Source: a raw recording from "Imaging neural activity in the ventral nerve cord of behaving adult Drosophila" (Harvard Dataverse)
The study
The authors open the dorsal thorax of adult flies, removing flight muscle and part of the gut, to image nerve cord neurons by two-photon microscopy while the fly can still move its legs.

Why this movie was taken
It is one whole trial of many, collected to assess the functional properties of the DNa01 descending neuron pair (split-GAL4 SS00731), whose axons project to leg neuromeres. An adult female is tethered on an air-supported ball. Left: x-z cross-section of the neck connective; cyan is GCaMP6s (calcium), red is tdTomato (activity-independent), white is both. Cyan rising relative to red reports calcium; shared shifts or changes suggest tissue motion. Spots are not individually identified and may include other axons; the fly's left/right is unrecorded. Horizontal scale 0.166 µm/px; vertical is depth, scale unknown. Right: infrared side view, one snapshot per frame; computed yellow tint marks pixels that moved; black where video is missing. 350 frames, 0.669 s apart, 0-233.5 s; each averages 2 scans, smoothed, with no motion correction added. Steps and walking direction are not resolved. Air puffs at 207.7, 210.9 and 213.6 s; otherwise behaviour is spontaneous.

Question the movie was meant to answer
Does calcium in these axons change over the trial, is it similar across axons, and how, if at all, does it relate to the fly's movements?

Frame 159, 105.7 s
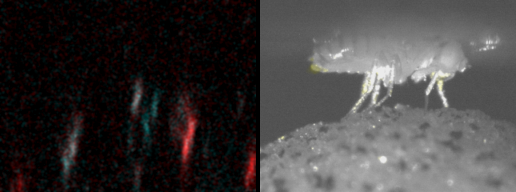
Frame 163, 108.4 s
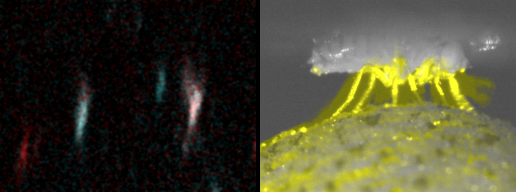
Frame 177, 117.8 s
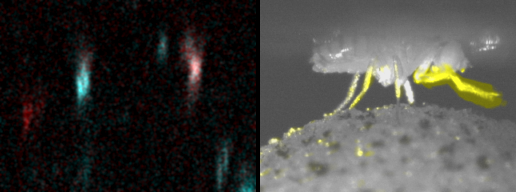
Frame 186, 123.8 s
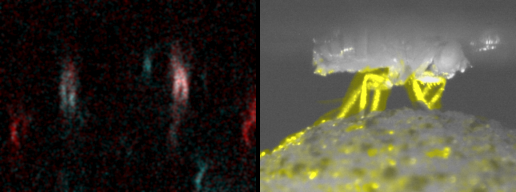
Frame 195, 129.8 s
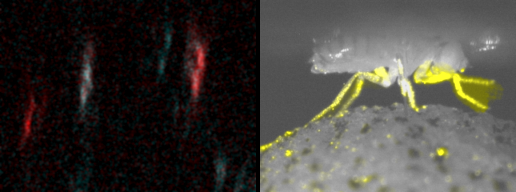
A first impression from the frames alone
Calcium passes from one axon to the other during continuing movement. Seen: after walking resumes at 119.8 s, the first axon falls from a clear GCaMP excess to balance by 123.8 s, while the second roughly doubles by 122.4 s. Opposite changes also occur at 34–40, 95.7–97.0 and 214–220 s, so this is a repeated pattern. Shared motion should not push the two ratios apart. Established: left-right differences in DNa01 and DNa02 have been linked to rotation. Inference: alternating steering drive or mutual inhibition upstream; the movie cannot choose between them.

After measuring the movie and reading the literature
Paired walking neurons swap activity as fly moves
While a fly moves on and off, calcium in one of two bright nerve fibres fades as it rises in the other; such swaps are occasional here, and the source paper already links left-right differences in these neurons to turning.

The test that would settle the meaning of this event, ball yaw, cannot be run: no yaw trace is supplied, and an indirect substitute failed. A movement-map decoder carried the shared signal between the two trials of fly 1 (r = 0.80, 0.83) but not the left-right difference (r = 0.11, 0.00).

The event itself is real. Between 119.8 and 123.8 s the left-hand axon's GCaMP/tdTomato ratio falls from 1.70 (peak 2.02) to 0.99 while the right-hand axon's doubles from 0.42 to 0.85 by 122.4 s. The swing in the log difference, about 1.0, is several times the resting scatter. Mask size, red-only masks, raw green, and different gamma and floor assumptions all keep it. Two-scan averaging doubles moving axons and blurs timing, but cannot push one ratio up and the other down; red shows 0 of 222 opposite steps. Movement, however, is intermittent and ends at 125.1 s.

It recurs, but is not the rule. I count 20 events in 4 of 4 movies (6, 4, 1 and 9), yet opposite steps exceed chance in none, and in this trial same-direction steps outnumber them 57 to 20. Of the first reader's other windows, 34-40 s is clear, 95.7-97.0 s is mostly one axon rising, and 214-220 s is staggered. Away from bout edges the axons correlate positively in 3 of 4 movies (0.35 to 0.62). Fly4 alone, 1 of 3 flies, is opposed (-0.59); two cruder fly4 measures were not significant.

Why does the first axon fall? Its 4.0 s half-time is what loss of drive gives. Across the 20 events, none falls faster than the quick quartile of 44 decays at 22 stops. Because slow indicator decay sets that limit, inhibition is neither shown nor excluded.

The biology is in print. The source paper, nearest of those opened, reports moderate left-right DNa01 correlation (0.53 +/- 0.17, 4 flies) and same-side turning with left or right events. Later paired recordings and ratiometric imaging tie the DNa01 right-left difference to rotational velocity; see-saw inputs are proposed for DNa02. What remains is descriptive timing of single handovers, and a weak one-fly lead that coupling differs between animals.

Verdict: a genuine observation of a published property. Steering asymmetry over a shared movement signal is the best account (about 70%, resting mainly on print), with unrelated fluctuation the main rival (25%). Turning, axon identity and mechanism are untested here.

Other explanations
1. Independent fluctuation of two locomotion-tuned axons, with no reciprocal or steering drive. For: opposite steps are not above chance in 4 of 4 movies by count (P = 0.95, 0.87, 0.99, 0.26). Against as a general account: fly4 r = -0.59 away from bout edges, and published yaw links. About 25% for this event.
2. Cross-inhibition silencing the first axon. For: a see-saw input circuit is proposed for DNa02. Not needed: A falls at -0.17/s (half-time 4.0 s), and across 20 events the steepest fall is -0.25/s, 0 of 20 beyond the fast quartile (-0.248/s) of 44 axon decays at 22 stops. But indicator decay sets that ceiling, so this test cannot reveal or exclude inhibition. It is not exclusive of the steering account; no independent probability can be set from this movie.
3. Motion, depth or the 2-scan averaging. Averaging doubles images of a moving axon and blurs timing, but acts on both channels and both axons; red opposite steps are 0 of 222 in this movie (1-2 in fly2 and fly4). About 3%.
4. Display clipping, gamma or floor. Counts of saturated pixels are low and alternative gamma or floor values keep the result. About 1%.
5. The two axons are not a DNa01 pair. Spots are not identified in the record; about 5% (inference from spacing and symmetric expression).

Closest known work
Nearest: PMC6197219 (opened, source). Same line, preparation and data set; reports left-right divergence and same-side turning. What is left: the timing of single handovers and their decay rate, which is descriptive detail.
PMC12279373 (opened, passages): dual DNa02 recordings are anti-correlated during turning and hyperpolarised at stops; right-left difference predicts rotational velocity; 'similar results in dual recordings from DNa01'; see-saw circuit proposed for DNa02. Differs: electrophysiology.
PMC12778575 (opened, passages): red-normalised calcium imaging; DNa01 right-left difference correlates with rotational velocity in 10 flies. Same driver halves; jGCaMP7s with CyRFP1.
PMC9605690 (abstract opening only; not opened): population imaging of descending neurons; less specific.

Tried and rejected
Lead-lag opposition by cross-correlation: none in the main movie (minimum -0.14). Movement-map decoding of the left-right difference across fly1 trials: failed, with the shared signal as a working positive control. Saturation as the source of fly4 opposition: not supported (low-saturation frames r = -0.09 against -0.15 in all moving frames, both weak). Fly4 opposition as a by-product of motion regression (r = -0.73): rejected, since it stays at -0.59 to -0.66 without regression once bout edges are dropped. Active suppression from fall rate: none visible, but the test is limited by indicator decay. Excess of opposite steps over chance: not found in any of 4 movies. Tracking of B fails briefly near 227 s in the main movie, outside the quoted windows.

